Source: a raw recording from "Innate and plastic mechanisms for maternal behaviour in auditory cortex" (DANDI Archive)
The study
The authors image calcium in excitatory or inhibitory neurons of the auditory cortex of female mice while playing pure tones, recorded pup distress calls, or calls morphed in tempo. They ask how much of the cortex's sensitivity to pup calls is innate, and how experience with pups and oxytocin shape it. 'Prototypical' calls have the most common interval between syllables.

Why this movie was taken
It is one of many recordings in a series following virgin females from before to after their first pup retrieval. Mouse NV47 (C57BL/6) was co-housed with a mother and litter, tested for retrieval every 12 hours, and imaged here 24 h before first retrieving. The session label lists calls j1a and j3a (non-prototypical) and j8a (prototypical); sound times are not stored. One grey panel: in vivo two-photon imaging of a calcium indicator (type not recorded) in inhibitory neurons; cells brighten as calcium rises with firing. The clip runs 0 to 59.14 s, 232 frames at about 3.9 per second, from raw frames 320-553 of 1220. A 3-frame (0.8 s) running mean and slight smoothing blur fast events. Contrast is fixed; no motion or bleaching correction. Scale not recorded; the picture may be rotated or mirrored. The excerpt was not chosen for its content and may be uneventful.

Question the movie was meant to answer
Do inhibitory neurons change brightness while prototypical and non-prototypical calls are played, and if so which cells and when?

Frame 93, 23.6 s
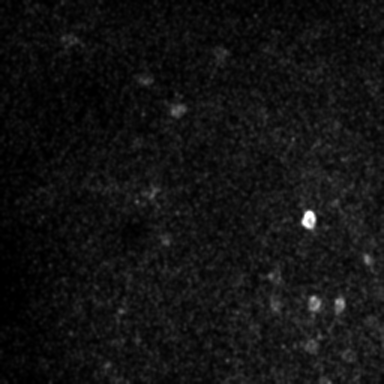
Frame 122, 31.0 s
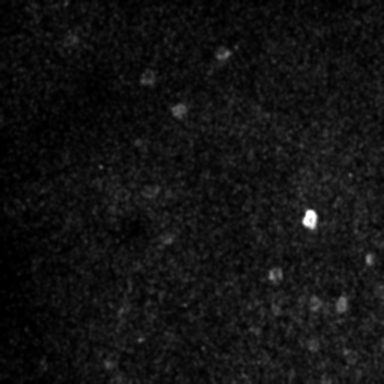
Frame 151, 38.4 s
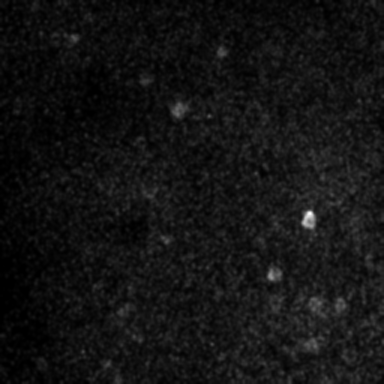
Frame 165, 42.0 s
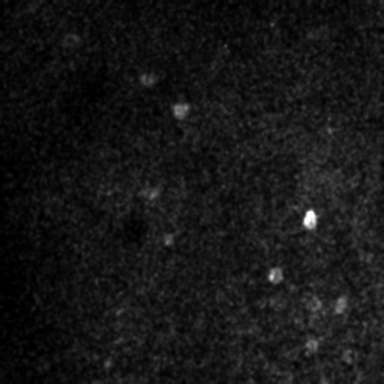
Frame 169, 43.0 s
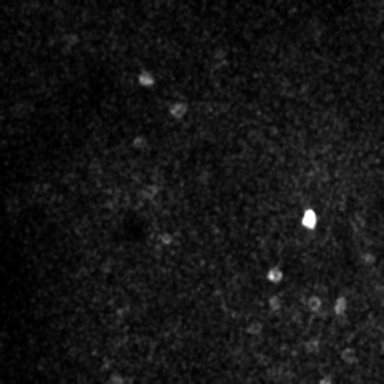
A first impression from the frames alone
One distant interneuron repeatedly brightens a second or more after the other, and is faint when the shared bout begins. Seen: in several bouts the first distant cell rises and the second follows. The first is visible near 21.8 s and faded by 25.3 s, when the second has appeared. The first is up at 28.7 s and the second is clearer at 30.2-31 s. The first is bright at 43.0 s while the second is almost invisible, and the second is strong only at 45.8 s. The first has risen by 52.2 s and the second by 54 s. The second cell is also near its dimmest at 42.2 s and 50.7-51.7 s, just as bouts begin. Inference: a repeated order is more than shared drive with random scatter. The late cell could be inhibited at bout onset and then released, be fed by slower facilitating or neuromodulatory input, or need summed activity to fire. Known from other work: interneuron classes inhibit one another, and facilitating synapses recruit some classes late. The notes mention gradual climbs of this cell but do not treat the lag as a repeating feature.

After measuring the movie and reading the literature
One inhibitory neuron usually joins bouts late
In one mouse's auditory cortex, one inhibitory neuron tended to brighten about half a second to two seconds after its neighbours in shared bouts of activity (5 of 7 bouts that could be scored), in all three recordings of that field, whether pup calls or pure tones were played; why it is late is untested.

Limits first. This is one cell in one mouse, with no cell type, behaviour or sound times. Strict regression of motion, dim cells, focus or neuropil moves the lag peak to zero in some pairs, and the tests that would settle the cause (typing, stimulus times, all 1220 raw frames) could not be run.

Inhibitory neurons in this field brighten together in bouts of several seconds. The first reader noticed that one upper cell (C) follows another (B). In the main clip their correlation is 0.49 at zero lag, 0.60 with C delayed by a second, and 0.21 with C advanced. Control pairs such as A-B and A-H peak at zero.

The same field was recorded twice more, with prototypical calls and with pure tones, and the order appears in both. C trails six other active cells in all three recordings, 18 of 18 pairs, though these share one cell and are not independent. No shuffle of 2,000 reached the pooled value. Counting bouts by a fixed rule gives a milder picture: C is later than B in 5 of 7 scorable bouts, median half a second, or 4 of 4 by a different onset reference, median one second. C is 'usually late', not always by 'a second or more'.

Could the display or a slow signal do this? The brightest cell is clipped in about 30% of frames, so I repeated the timing with its unclipped rim and with five other cells. C's rises trail by 1.0-1.3 s, its falls by 0.3-0.5 s. A slow exponential filter of the same references gives similar, smaller lags for both, and noisy versions rarely reproduce the gap (0-14 of 200). This favours late recruitment over slow kinetics. Single reference cells are less tidy: against E and K the falls are also late, and against I and K the pooled rises are only 0.26 s late. A leaky integrator also describes C's trace well, so integration to a threshold remains possible. Centred averaging and 59-s excerpts cannot create an order, but the excerpts limit the number of bouts.

The idea that C is inhibited at onset and then released rests on one event. At 41.5 s C falls as the others rise, but three other large bouts show no step down.

No cell as late was found among 17 correlated site-traces in mouse NV25; NV41 was uninformative.

The source paper could not be opened; its abstract does not mention ordering. The nearest work opened describes somatostatin cells recruited late over tens of milliseconds. What remains new is a second-scale late place for one untyped cell across three recordings. The order is real but variable; the mechanism is open.

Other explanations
1. Slower calcium handling in C (about 15%). For: a leaky-integrator filter of A fits C better than or about as well as a delay (R2 0.42 vs 0.36, 0.15 vs 0.16, 0.72 vs 0.58), deconvolving C with a long decay shortens the lag to 0-0.5 s in most cases, and C's falls do lag E and K. Against: the slow-filter surrogates; rise speed and autocorrelation width like A's and B's.
2. Movement, depth drift or neuropil (about 15%). For: motion explains 8-25% of C; regressing motion, dim cells and focus together moves the peak to 0 s for B->C and A->C in the main clip and A->C in the tone clip; regressing motion, dim cells and neuropil does so for both pairs in those two clips. Against: forward asymmetry stays positive (0.13-0.34) in all three under the first model; the focus proxy is contaminated by activity (r=0.76 with B in the main clip); the lag is unchanged by neuropil weight 0, 0.5 or 1.
3. Inhibited at onset, then released (about 10%). For: the 41.5 s dip. Against: 3 of 4 large bouts show none.
4. Chance order under shared drive (about 5%): shuffles and replication oppose it.
5. Different preferred sounds in a fixed order (about 5%): similar lag with tones and calls opposes it; sound times are missing.

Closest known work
Nearest opened: PMC10601374, delayed recruitment of somatostatin interneurons by facilitating synapses. Same: late recruitment of one interneuron class. Differs: tens of milliseconds, whisker cortex, slices and probes. What is left as new is a lag of about 0.5-2 s in one untyped auditory-cortex cell, repeated across three recordings.
PMC5030095 (opened): VIP, SST and PV cells and running; VIP cross-correlation peaks around zero time and SST is weaker in darkness; no late single cell in the passages read.
PMC5946730 (opened): class-specific locomotion effects and spontaneous correlations; no second-scale order in the passages read.
PMC9279161 (opened): subtypes differ in state modulation; no onset lags in the passages read.
PMC8387235 (opened): virgin co-housing and auditory cortex; no interneuron order in the passages read.
PMC12411278 (not opened, abstract only): hippocampal PV spiking followed by a later widespread change.

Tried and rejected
Display clipping of A as the source of the rise/fall difference: it persists with A's unclipped rim and with A left out. Neuropil subtraction: same lag at weights 0, 0.5 and 1. Three-frame averaging: centred and identical for all cells, so it blurs but cannot create an order (inference). Line-scan timing: at most 0.26 s (inference). Only large bouts: the B->C lag remains without them but shrinks to +0.51, +0.77 and +1.02 s, and A->C to +0.26 s in the main clip. Onset inhibition as a rule: 1 of 4. A fixed one-second delay: rejected; lag varies with bout and reference cell. Late cells in other mice: none clear.

